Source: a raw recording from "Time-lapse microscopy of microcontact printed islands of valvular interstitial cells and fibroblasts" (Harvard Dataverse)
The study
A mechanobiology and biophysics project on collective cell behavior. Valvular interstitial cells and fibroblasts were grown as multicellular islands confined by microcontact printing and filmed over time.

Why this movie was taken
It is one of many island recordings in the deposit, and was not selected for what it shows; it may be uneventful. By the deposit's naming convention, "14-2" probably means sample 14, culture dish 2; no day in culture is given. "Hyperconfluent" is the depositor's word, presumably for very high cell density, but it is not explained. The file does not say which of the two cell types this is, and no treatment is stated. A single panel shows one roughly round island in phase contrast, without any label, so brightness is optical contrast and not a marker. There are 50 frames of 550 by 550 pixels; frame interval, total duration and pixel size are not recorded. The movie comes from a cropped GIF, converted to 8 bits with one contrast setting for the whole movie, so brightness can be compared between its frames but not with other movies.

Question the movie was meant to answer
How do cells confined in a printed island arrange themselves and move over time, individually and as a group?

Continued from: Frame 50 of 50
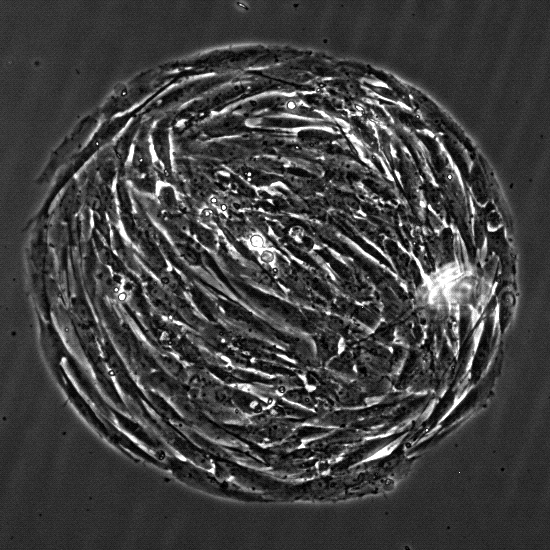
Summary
Crowded mesenchymal cells, probably contracting against their neighbours and the printed border, hold a stable pattern while individual cells turn over. Times are frame numbers, as the interval is not recorded. Rim cells circle the edge, and an oblique core array meets them at two mismatch zones. These are a pair of +1/2 defects, as found for other spindle-shaped cells in small discs [PMC8767198], and the layout survives to frame 50.

Within it, cells round up, and some form touching pairs that flatten among their neighbours (frames 11 to 13, 19 to 21, 29 to 31, 36 to 39 and 45 to 47), which best fits division. Some divide without being caught fully round (frames 35 to 37 and 47 to 49). Other rounded cells have unknown fates. One lower core sphere does not respread and disappears after frame 36, probably a dead cell. Focus was poorer before frame 26, so early rounding was harder to judge.

The sheet also flows slowly. Rim layers creep inward by about a sixth of the radius over the movie while the border stays put, and the core swings several degrees clockwise. A heaped mass stays near the right rim throughout.

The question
The movie answers this largely. The arrangement is clear: cells follow the border at the rim, align obliquely in the core and change direction abruptly between them. Individually, cells round, respread and slide past neighbours; frames 43 to 44 show a junction shifting along the upper left rim. As a group, they do not rotate as a whole: the rim's net turn is about 2 degrees or less, whereas the rim of another island in the deposit (13-1) turns by about 20. Their shared motion is instead inward, at 0.1 to 0.5% of the radius per frame at the rim. That other island shows it too, so it is not special to this hyperconfluent recording.

Physical speeds remain unknown, because interval and scale are missing, and cells were not tracked singly. One island cannot show what crowding causes.

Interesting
1. The inward creep beneath a fixed border means the edge must be refilled, by division, spreading or outward crawling under the visible cells. Confined cell aggregates show such a circulation, with outward migration at the surface and inward flow above [PMC11285874]; whether that holds here is a guess. I am confident of the motion, not its cause. Confocal tracking of labelled nuclei would show the return path, and myosin inhibition would test contractility.

2. Many touching pairs lie along local alignment, but one in frame 30 lies across it before its cells spread along neighbours by frame 31, and another pair seems to turn in frames 31 to 33. Respreading may correct misaligned divisions; in other cells, daughters respread along retraction fibres into the mother's footprint [PMC7614879]. I am moderately sure; labelled spindles with daughters tracked would test this.

3. The left mismatch zone moves in and out (frames 29 to 33) yet ends nearly 30 degrees farther clockwise, while the lower right one mostly stays. The heaped mass lies about 0.4 of the radius from that steadier zone, so it might anchor it, but it does not sit on the defect. Cause is uncertain; comparing many islands with and without heaps would test it.

